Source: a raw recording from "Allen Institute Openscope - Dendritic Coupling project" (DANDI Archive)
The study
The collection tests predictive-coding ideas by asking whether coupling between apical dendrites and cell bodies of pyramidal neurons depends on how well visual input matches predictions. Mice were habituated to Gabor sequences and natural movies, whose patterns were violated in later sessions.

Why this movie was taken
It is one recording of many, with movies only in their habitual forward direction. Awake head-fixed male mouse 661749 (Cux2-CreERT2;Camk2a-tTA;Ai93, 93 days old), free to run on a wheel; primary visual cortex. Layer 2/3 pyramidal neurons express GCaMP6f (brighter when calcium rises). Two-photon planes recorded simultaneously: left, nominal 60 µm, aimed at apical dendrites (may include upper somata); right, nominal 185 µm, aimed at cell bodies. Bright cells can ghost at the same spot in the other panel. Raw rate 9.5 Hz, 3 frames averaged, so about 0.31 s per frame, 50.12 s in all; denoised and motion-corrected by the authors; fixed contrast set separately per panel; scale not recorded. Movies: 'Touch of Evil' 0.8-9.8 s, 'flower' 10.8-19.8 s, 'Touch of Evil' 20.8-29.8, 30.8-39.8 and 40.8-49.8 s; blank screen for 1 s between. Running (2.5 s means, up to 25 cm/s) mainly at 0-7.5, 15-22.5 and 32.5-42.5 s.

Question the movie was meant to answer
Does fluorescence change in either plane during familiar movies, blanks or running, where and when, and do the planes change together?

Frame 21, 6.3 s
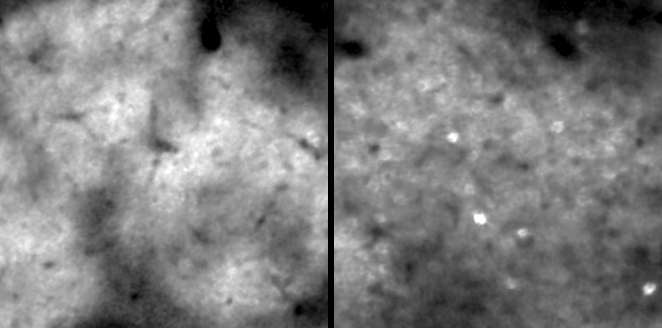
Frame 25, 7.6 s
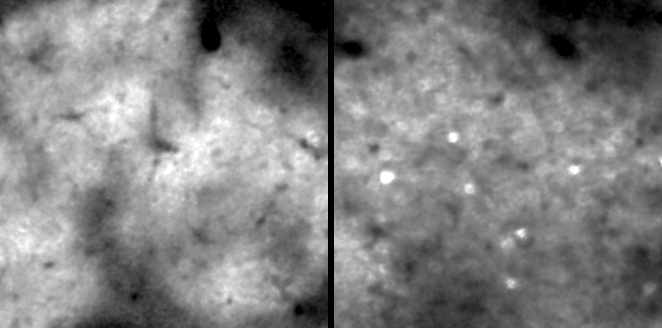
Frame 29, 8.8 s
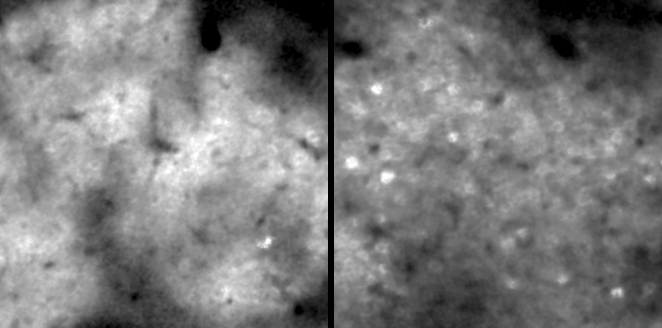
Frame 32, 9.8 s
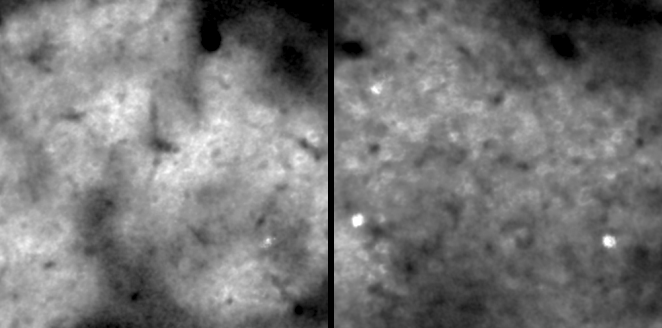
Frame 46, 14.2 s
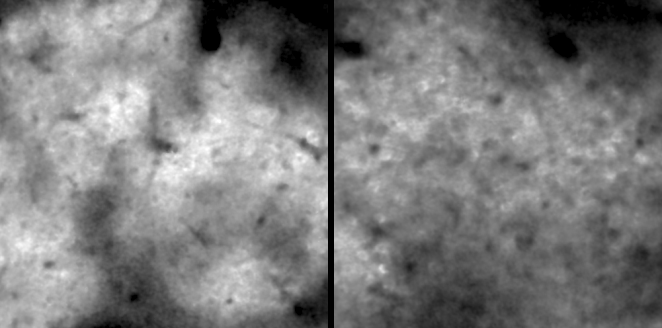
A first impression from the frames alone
Apical profile leads its underlying soma and is strongest in the showings with running. Seen: the small apical profile lights at 8.8 s before the soma saturates at 9.5 s. In the third showing it lights at 38.1-38.5 s, about a second before the soma rises, then flashes again with it at 39.7 s and goes dark first. The soma also fires in the second and fourth showings, but the profile is small in the second and absent in the fourth. Established: a backpropagating spike should not raise dendritic calcium well before somatic calcium. Inference: this could be local tuft calcium from feedback input that precedes somatic firing and depends on state, so the same somatic output occurs with or without apical recruitment. A separate, similarly tuned superficial process is equally possible.

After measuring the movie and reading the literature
Surface signal precedes the cell beneath it
Near the end of one familiar film clip, a small structure near the brain surface brightened before a nerve cell about 125 micrometres below it, clearly so in three of six showings on two days a week apart, but it is not shown that the two belong to the same cell, and two neighbouring cells that prefer slightly different moments explain it at least as well.

The decisive test, tracing the superficial structure down to the deep soma, cannot be run. What follows concerns one pair in one mouse.

The first reader's timing is right, with narrower counts. Near the end of 'Touch of Evil' both structures respond at about 7-9 s into the film. Over six showings on two days a week apart, the surface structure leads at half-rise by more than a frame in three (0.59, 1.07, 0.88 s) and by less than a frame in two; in one it is silent while the soma fires fully. The soma is never first, but the peaks fall in the same frame in three of the five joint events. In the third main showing the structure also flashes about a second early while the soma stays flat. Focus, motion, ghosting and clipping do not explain this. Frame averaging and denoising make the sub-frame leads unsafe, but should not create events in one plane alone.

The recurrence a week later is good for the structure, whose registered position agrees within about 1 px, and weaker for the deep spot, which is dim.

The cause is not seen. A lead of up to a second is not spread within a cell: it is local tuft calcium, or a second neuron preferring a slightly earlier moment. I lean to the second neuron, about 55%. The signals dissociate both ways, and in the main movie a soma 271 px away tracks the structure better than the one beneath (0.79 against 0.60). That argument does not repeat on day 100, where the co-located spot is best or joint-best (0.82-0.84 against 0.82). The structure is also this soma's best superficial match and looks branched. Such a match this close arises by chance in 0.9% of displacements for this structure, but 9.7% once the choice among 25 structures is allowed for. Same-cell readings together keep about 40%.

Dependence on running is unproven. Superficial and deep activity as a whole rank the main showings much the same way, the mouse had stopped at the first event, and day 100 has no still showing. The odd part is the soma, which fires equally in all four.

Nearest opened work is PMC6974354: in traced L5 cells almost all tuft events reach the soma, many somatic events fade before the tuft, and running does not change coupling. What is left as new is a film-locked surface lead in one untraced L2/3 pair. The record reports no such result. The archived stack and all showings at raw rate would decide between one cell and two.

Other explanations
1. Same neuron, local tuft calcium that precedes and can occur without somatic firing (about 33%). For: 8 px offset, profile is this soma's best superficial match, recurrence a week later, branched shape, shared bump in main 2, best or joint-best match on day 100. Against: large tuft-only event, remote soma better in the main movie, lead of up to a second, no traced continuity.
2. Same neuron, weak somatic response missed (about 7%). PMC6974354 states ex vivo that single somatic spikes can be missed while the dendrite is bright. It fits main 3's first event; main 4 then also needs loss of signal on the way to the tuft, which that paper reports for about 40% of somatic events in L5.
3. Axon or process of a third cell (about 4%). Local collaterals of a distant matched cell are not excluded; the soma-sized bright area argues against.
4. Crosstalk, motion, focus, clipping or averaging alone (about 1%). Cannot make the two-way dissociation, but can account for the sub-frame leads in main 2 and 3.

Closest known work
PMC6974354 (opened, passages), the nearest: semi-simultaneous soma-trunk-tuft imaging in awake V1. Same: two depths compared; running raises both; about 40% of somatic events fade before the tuft, which would cover main 4. Differs: L5, sparse labelling, traced cells, gratings; almost every tuft event is seen in the soma and locomotion does not change coupling. Left as new: only a film-locked surface lead and one surface-only event in a single untraced L2/3 pair.
PMC10860604 (opened, passages): same programme, apical and somatic planes in separate recordings. It cites Smith et al. 2013 for local L2/3 dendritic bursts with tuning similar to but different from the soma, and Kerlin et al. 2019 for compartmentalised events (known here only through it).
Abstract only, not opened: PMC10192216 (that dataset), PMC5030095 (running raises V1 pyramidal responses), PMC13537764 (tuft and soma differ in frontal L5).

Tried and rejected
- Drift or focus for the silent fourth showing: rejected.
- Ghosting between planes: rejected.
- Clipping as the source of the lead: rejected; unclipped pixels lead too.
- 'The soma beneath is the unique match': fails in the main movie. 'A remote cell is always better': fails on day 100.
- Gating of this profile by running: not supported; the whole superficial field ranks alike, 2 of 4 main showings had running before or during the event, and both day-100 events had running, so there is no still comparison there.
- Significance of co-location: 0.9% if prespecified, 9.7% after selection.
- Cross-day identity: a local patch match that I first ran with a large edge patch disagreed (0.45). Centred patches give a shift of (-6,+24) px at r=0.68, placing the profile within about 1 px of the day-100 structure; 3 of 41 superficial ROIs there fire exclusively late in both showings. Identity of the profile is likely. The deep counterpart is dim and fuzzy, so less certain.

